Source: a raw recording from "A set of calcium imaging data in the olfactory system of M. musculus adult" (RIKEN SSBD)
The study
The authors use in vivo two-photon GCaMP imaging at several stages of the adult mouse olfactory system (sensory neurons, their axon terminals, mitral/tufted cells) to compare activity during nasal airflow and during odors.

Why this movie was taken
It is one of a series of short scans of the dorsal olfactory bulb in a living, anesthetized mouse, showing mitral/tufted cell dendrites in glomeruli, with GCaMP3 (brighter when calcium rises). No odor is listed; sniff times and the airflow condition are not given. Both panels show the same 509 x 56 µm strip, 0.66 µm per pixel (enlarged 3x). Top, gray: fluorescence, fixed contrast, gamma 0.8, lightly smoothed. Bottom: dF/F against the mean of the whole movie (5 µm blur): black no change, red +12%, yellow +32%, white +60% or more, blue -10%, cyan -20%. 120 frames, 0.061 s apart, 0.0 to 7.3 s. The baseline is not a rest period, detector offset is not subtracted, and motion and bleaching are uncorrected, so drift or movement can look like dF/F change. No individual glomerulus is labelled. It was not picked for its content and may be uneventful.

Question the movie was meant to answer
Does calcium in these dendrites fluctuate without a listed odor, and if so where and with what timing?

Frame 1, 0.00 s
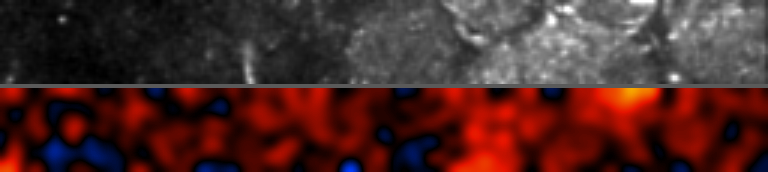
Mitral and tufted cells, the output neurons of the olfactory bulb, each send an apical dendrite into a glomerulus, where it branches into a tuft. There, axons of sensory neurons expressing one odorant receptor release glutamate onto the tufts, while periglomerular and other local interneurons shape the response. Depolarisation and spikes that invade the tuft let calcium in, and GCaMP3 brightens, lagging and smoothing the electrical events. Sister cells share input and are coupled within a glomerulus, so a tuft region tends to rise and fall together. In other work, airflow alone is thought to drive sensory neurons, partly mechanically [PMC7378796], and the bulb also has intrinsic rhythms; this scan asks whether such activity appears with no listed odor.

Several rounded, densely labelled glomeruli crowd one half of the strip, their packed tufts giving a granular neuropil separated by darker gaps, probably cell bodies, vessels or unlabelled processes. The other half is dim, with a few thin processes, so its patchy dF/F is mostly noise. The bright tufts sit modestly above their movie mean, most clearly in an area that spans a small, bright-rimmed glomerulus and the adjoining part of the large central one, and at a small spot on the rim of a second small glomerulus. This may be calcium already elevated in more than one glomerulus, but unbleached indicator or movement could contribute, and one frame cannot reveal a rhythm.

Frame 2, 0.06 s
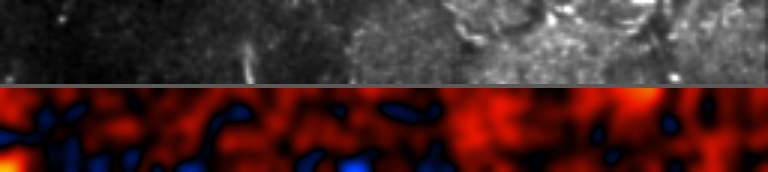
The tufts show no clear new calcium event over these 61 ms, but the starting elevation is no longer changing as one unit. The small bright-rimmed glomerulus stays up, at roughly 6-9% above its movie mean, while the central glomerulus beside it eases from about 5% to 3%. Finer patches inside both rearrange, as photon noise would make them do. The persistence makes a single noisy frame a poor explanation for the whole area. GCaMP3 lets go of calcium with a half-time of about 130 ms at body temperature [PMC4630588], so calcium left from activity just before the scan could still hold it up, but so could unbleached indicator or a slight offset in tissue position.

The spot on the second small glomerulus's rim stays raised but weaker, a one-frame change that cannot yet be called calcium clearance. The new high patch at the far edge of the dim half has no matching brightening dendrite and is probably noise over a low baseline.

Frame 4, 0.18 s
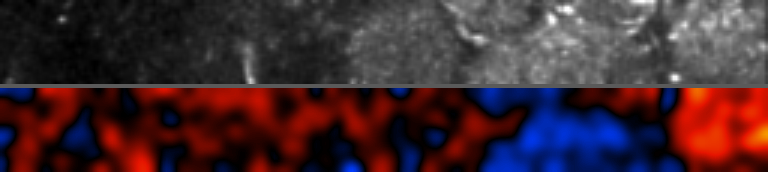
Two neighbouring tuft populations now move in opposite directions, the first change here that looks like glomerular calcium activity. Calcium probably rises in the tufts of the glomerulus at the far end of the densely labelled half: its dF/F climbs across most of its visible neuropil to about 8% by 0.12 s and about 11% at 0.18 s. The large central glomerulus keeps falling, from about 3% above its movie mean to roughly 5% below, first in part of its neuropil and then across most of it. The small bright-rimmed glomerulus drops with it, from about 8% above to 3% below. The dark gap beside the far glomerulus separates the two responses, as expected if sister tufts share drive.

The fall probably reflects calcium clearance as firing drops, through waning input or local inhibition. In other work, mitral and tufted cells lock to different phases of the sniff even without odor [PMC7378796], but no rhythm is established here. Bleaching cannot produce opposite changes, and the landmarks hold still, though slight focal movement remains possible. Unbleached indicator now poorly explains the earlier elevation of the central and bright-rimmed glomeruli.

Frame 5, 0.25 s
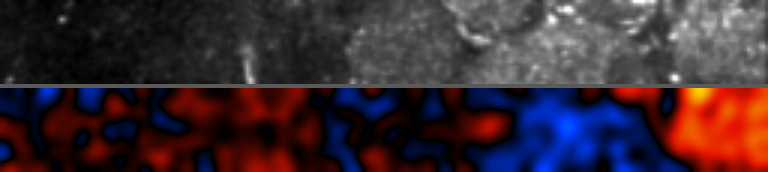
Calcium is still building in the tufts of the far-end glomerulus. Averaged over its visible neuropil, its dF/F goes from about 11% to about 14%, with one edge patch reaching about 30%. A climb over several frames suggests that its mitral and tufted cells are still being driven, though GCaMP3's lag could stretch a shorter burst of spikes. Because the whole neuropil rises together, drive shared through sensory input and coupling between sister dendrites is likelier than one active dendrite.

The central glomerulus has stopped falling as a whole and stays roughly 5% below its mean. Its deeper patch is no larger than frame-to-frame noise, so its tufts are probably in a low-calcium phase, with little new firing. The dim neighbouring glomerulus on its other side stays near its mean, with mixed small patches, so neighbouring glomeruli are not following one bulb-wide signal. Whether the two active ones truly alternate needs another cycle.

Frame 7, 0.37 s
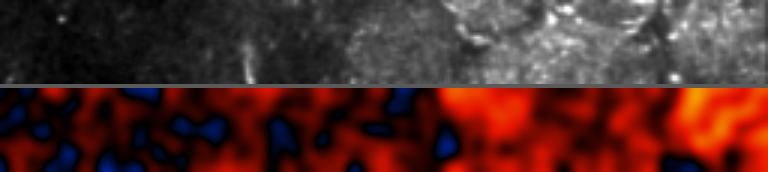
Calcium is rising again in the central glomerulus's tufts, so their mitral and tufted cells have probably resumed firing. Their dF/F climbs from about 5% below the movie mean to slightly above it at 0.31 s, then about 6% above across most of the neuropil at 0.37 s. The small, bright-rimmed glomerulus beside it recovers more strongly, from about 2% below to 10% and then 13% above, so it has now fallen and risen with the central tufts. A fresh volley of sensory input or release from local inhibition could drive both.

The far-end tufts peak near 15% at 0.31 s and ease to about 13% at 0.37 s; clearance may be starting, but one frame cannot establish it. Because the central rise overlaps this elevation, staggered timing fits better than strict alternation. The dim half does not brighten with the central and bright-rimmed glomeruli, so a brightness change shared by the whole field does not explain their rise.

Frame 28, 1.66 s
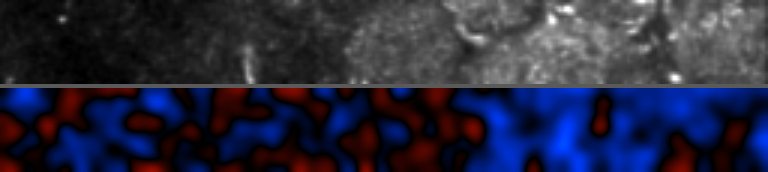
The central glomerulus's tufts have pulsed three times, at 0.74, 1.10 and 1.41 s, so their calcium is now rhythmic, while the far-end glomerulus has fallen quiet. The last pulse is the largest: central dF/F climbs from about 3% below the movie mean at 1.29 s to roughly 10-14% above at 1.41-1.47 s, then is about 5% below by 1.66 s. The rise stops at the glomerular boundary, as expected if sister mitral and tufted cells receive a shared volley. Fading input and local inhibition probably end it. A fall over 0.25 s is within reach of GCaMP3, whose dissociation half-time is about 130 ms at body temperature [PMC4630588], and the thin bright processes along the border do not brighten with the tufts, so movement need not explain it.

The spacing of 0.31-0.37 s fits the 2-4 Hz breathing of anesthetized rodents [PMC7378796], though without a sniff record that link is a guess. The dimmer neighbouring glomerulus had its own slower event: it climbed after 0.37 s, stood about 6-11% above its mean from 0.43 to 0.86 s with its peak at 0.74 s, and rises only weakly at 1.41 s. It is therefore responsive, but not to every central pulse. The far-end tufts decayed to their mean by about 0.8 s and then stay near it, so their strong early event did not recur with these pulses, weakening the idea of regular alternation.

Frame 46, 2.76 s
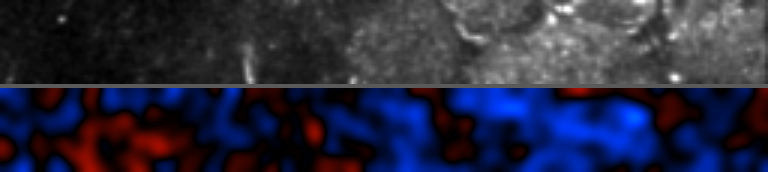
The central glomerulus keeps its pace through pulses near 1.78, 2.15 and 2.52 s, and the far-end glomerulus, quiet during the earlier pulses, joins the last of them. Far-end dF/F climbs from about 3% above the movie mean at 2.39 s to roughly 6-7% at 2.45-2.52 s, then eases back to the mean by 2.70 s, about half the size of its first event. The central tufts reach about 9-10% in their first two pulses but only about 4% at 2.52 s, from about 5% below at 2.39 s, and are about 8% below by 2.70 s. The far-end rise starts about a frame earlier, but both peak together, so overlapping pulses with variable recruitment now fit better than alternation. Each glomerulus probably draws a different share of a common drive, with inhibition varying its gain.

The small bright-rimmed glomerulus peaks at 2.58 s, one frame after the central tufts, and is also low by 2.70 s. A raised patch survives at that time among the bright processes between it and the second small glomerulus, and cannot be assigned to either. The dim neighbour follows at 1.78 s, with about 7%, but not at 2.15 or 2.52 s. These unequal responses argue against movement or a field-wide brightness change as the main cause.

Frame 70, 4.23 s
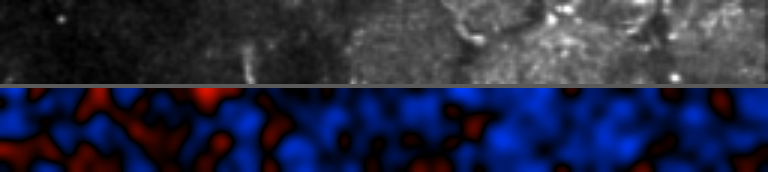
The central glomerulus's mitral and tufted cells are still pulsing, with four similar peaks of about 5-6% near 2.82, 3.19, 3.62 and 3.93 s, all weaker than the one at 1.4 s. In the last, its tufts go from near the movie mean at 3.86 s to about 6% above at 3.93 s, and are about 9% below by 4.17 s before easing partway back. The far-end glomerulus rises only briefly, mostly in its part nearest the dark gap, while the dim neighbour does not join at 3.93 s. The second small glomerulus on the central one's border rises at 3.68 s to about 8% and stays raised until about 4.05 s, through a central trough, so it follows its own time course. Recruitment therefore remains variable, probably because sensory drive and local inhibition change.

The fall after 3.93 s begins on the central glomerulus's side facing the dim neighbour and takes in the rest over about 0.12 s. Uneven clearance or inhibition among its tufts could do this. The rise at 3.93 s also shows weakly in the dark gap, unlike the earlier confined pulse, so scattered or out-of-focus light may contribute there.

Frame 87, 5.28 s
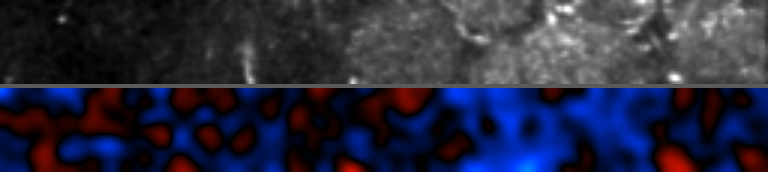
The central glomerulus's mitral and tufted cells pulse three times more, barely at 4.29 s, then to about 7% at 4.66 s and about 4% at 5.03 s, and return each time to a low-calcium state like that at 4.17 s. The cycling continues with no clear change in its resting level. The second small glomerulus along the border gives a clear event of its own, jumping to about 11% above its mean at 4.60 s, when the central tufts have reached only about 3%, and holding about 10% at 4.66 s. It is slightly raised again at 4.91 s, while the central tufts are still low.

The pulse at 5.03 s is uneven. The central tufts rise first and mainly toward the far-end glomerulus, to about 7% there, while the side facing the dim neighbour barely leaves its mean. By 5.09 s most of the central tufts are back at or below their mean, but the small bright-rimmed glomerulus is at its peak, about 10% above, and it then falls below its mean by 5.21 s. Central dF/F is about 8% below by 5.21 s, deepest at 11% on the side that hardly rose. Input and inhibition may reach different tufts with different strength. The far-end and dim neighbouring glomeruli stay about 5% below their means during this rise, which argues against a uniform brightness change and again shows selective recruitment.

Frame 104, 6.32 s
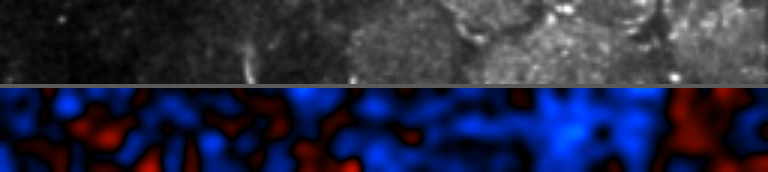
The central glomerulus's mitral and tufted cells are still cycling without a lasting change in calcium, and they have just produced one of their stronger pulses. After a weak one at 5.34 s, their tufts reach about 10% above the movie mean at 5.71 s, filling the glomerulus while the far-end tufts stay low. The dim neighbour follows this strong pulse two frames later, reaching about 8% at 5.83 s as the central tufts decline, so drive there probably arrives later or builds more slowly.

The next pulse is smaller. The central tufts go from about 4% below at 5.95 s to about 5% above by 6.07 s, and are about 7% below by 6.26 s. This rise is slightly stronger on the side facing the dim neighbour, whereas the pulses at 3.93 and 5.03 s favoured the other side, so a fixed sequence of input or inhibition across the tufts looks unlikely; variable recruitment or noise fits better. The small bright-rimmed glomerulus rises with the central tufts, to about 8%, and outlasts them at 6.13-6.20 s. The far-end tufts fall below their mean during this pulse, then edge back to it at 6.32 s, highest nearest the dark gap, while the central ones stay low. That may begin a delayed response, but one frame cannot establish it.

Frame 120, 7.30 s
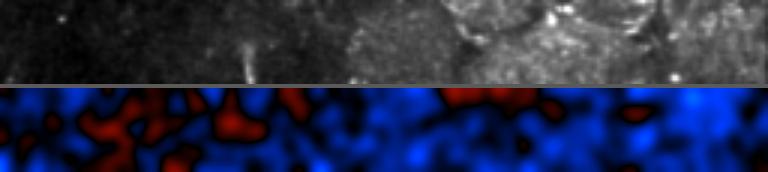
The central glomerulus's mitral and tufted cells fire three more modest pulses, near 6.44, 6.81 and 7.12-7.18 s, so their calcium rises and falls from start to finish with no listed odor. Each reaches only about 3-5% above the movie mean, from lows of about 6-10% below, and the last is falling again, to about 5% below, at 7.30 s. The far-end tufts did respond after 6.32 s: they reach about 4-5% above their mean at 6.38-6.44 s, overlapping the first of these pulses, then fall below it by 6.87 s and stay low. Their recruitment is again selective, and the dim neighbour stays mostly below its mean.

The small bright-rimmed glomerulus rises with the last two central pulses more strongly than the central tufts do, to about 8% at 6.81 s and 11% at 7.18 s. At 7.18 s the central tufts have held near 3% for two frames; a frame later it is still about 6% up while they are already below their mean, and a weak patch remains at 7.30 s. It outlasted them at 5.09 and 6.13 s as well, so slightly later drive or slower clearance is possible, but lines within a frame are scanned one after another over 61 ms, which could create most of so short a lag.

Breathing-linked airflow is a plausible source, but without a sniff record it is unproven. Bleaching may deepen these late lows by a few percent.

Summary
Mitral and tufted cells branch their apical dendrites into glomeruli, where sensory axons excite them and local interneurons shape the response. Spikes and depolarisation admit calcium, which GCaMP3 reports with a lag. The central glomerulus's tufts cycled throughout: low at 0.18-0.25 s, recovering by 0.37 s, then pulsing without a missed beat. Twenty peaks lie 0.36 s apart on average (2.8 Hz, each interval 0.31-0.43 s). Their size varies from about 2 to 14% above the movie mean, largest at 1.41, 2.15 and 5.71 s and weakest at 4.29 and 5.34 s. The small bright-rimmed glomerulus follows the same rhythm almost as strongly.

The others behaved differently. The far-end glomerulus rose from 0.12 s to about 15% at 0.31 s, decayed to its mean by 0.8 s, and later gave only small events, about 7% at 2.52 s and 4-5% at 6.38-6.44 s. The dim neighbour had a slow event of its own, up to 11% at 0.74 s, joined near 1.1 and 1.8 s, and followed the strong 5.71 s pulse, but ignored most others. A second small glomerulus on the central one's border rose at 3.68-4.05 s and to about 11% at 4.60 s, with little of the rhythm. Shared rhythmic drive reaching some glomeruli strongly and others hardly at all fits best, probably from breathing. The cycling neither stopped nor clearly changed pace.

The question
Yes, fluorescence that most likely reports calcium fluctuates with no listed odor. The central and bright-rimmed glomeruli carry a 2.8 Hz rhythm, and the far-end, dim and second small glomeruli show slower, irregular events. The confined central pulse at 1.41-1.47 s and the opposite far-end rise and central fall at 0.12-0.25 s are the best evidence against a uniform brightness change. Movement explains little that can be tested: sideways shifts stay below about a quarter of a micrometre, and thin bright processes on the central border carry under 1% of change at this rhythm against about 8% in the central tufts. Slight focal movement is not fully excluded. The falls, over about 0.2 s, are compatible with GCaMP3, whose dissociation half-time is about 130 ms at body temperature [PMC4630588]. The dim half shows no convincing dendritic signal, because its low baseline makes noise dominate dF/F.

Breathing cannot be established as the source without sniff times. The rate lies within the 2-4 Hz of anesthetized rodents, whose mitral and tufted cells lock to the sniff without odor [PMC7378796], and three other scans in this series show selective rhythms at 2.8-2.9 Hz. Slow drift, perhaps bleaching, lowers late values by a few percent.

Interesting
1. The central glomerulus keeps a steady pace while pulse size varies about sevenfold. A regular drive could meet changing sensory input or inhibition. The pace is certain and a calcium origin likely, but its source is unproven. Record respiration and a calcium-insensitive reference fluorophore, then block the nostril or control nasal airflow independently of breathing.

2. Neighbouring glomeruli differ in rhythm, not only in strength. The far-end, dim and second small glomeruli have slower events that skip most central cycles. Their sensory neurons might differ in mechanical sensitivity, or their cells might burst intrinsically. The selectivity is fairly certain, its cause unknown. Vary airflow while imaging sensory axons and tufts together, then block glutamate receptors.

3. The small bright-rimmed glomerulus repeatedly outlasts the central tufts, as at 5.09, 6.13 and 7.24 s, with an average lag of only about 26 ms. Later input or slower calcium clearance could explain this, but so could the order in which lines are scanned within each 61 ms frame, since timing also shifts across lines within the rhythmic region. Confidence in a true delay is low. Average many sniff-aligned cycles with faster imaging and correct each line for its scan time.

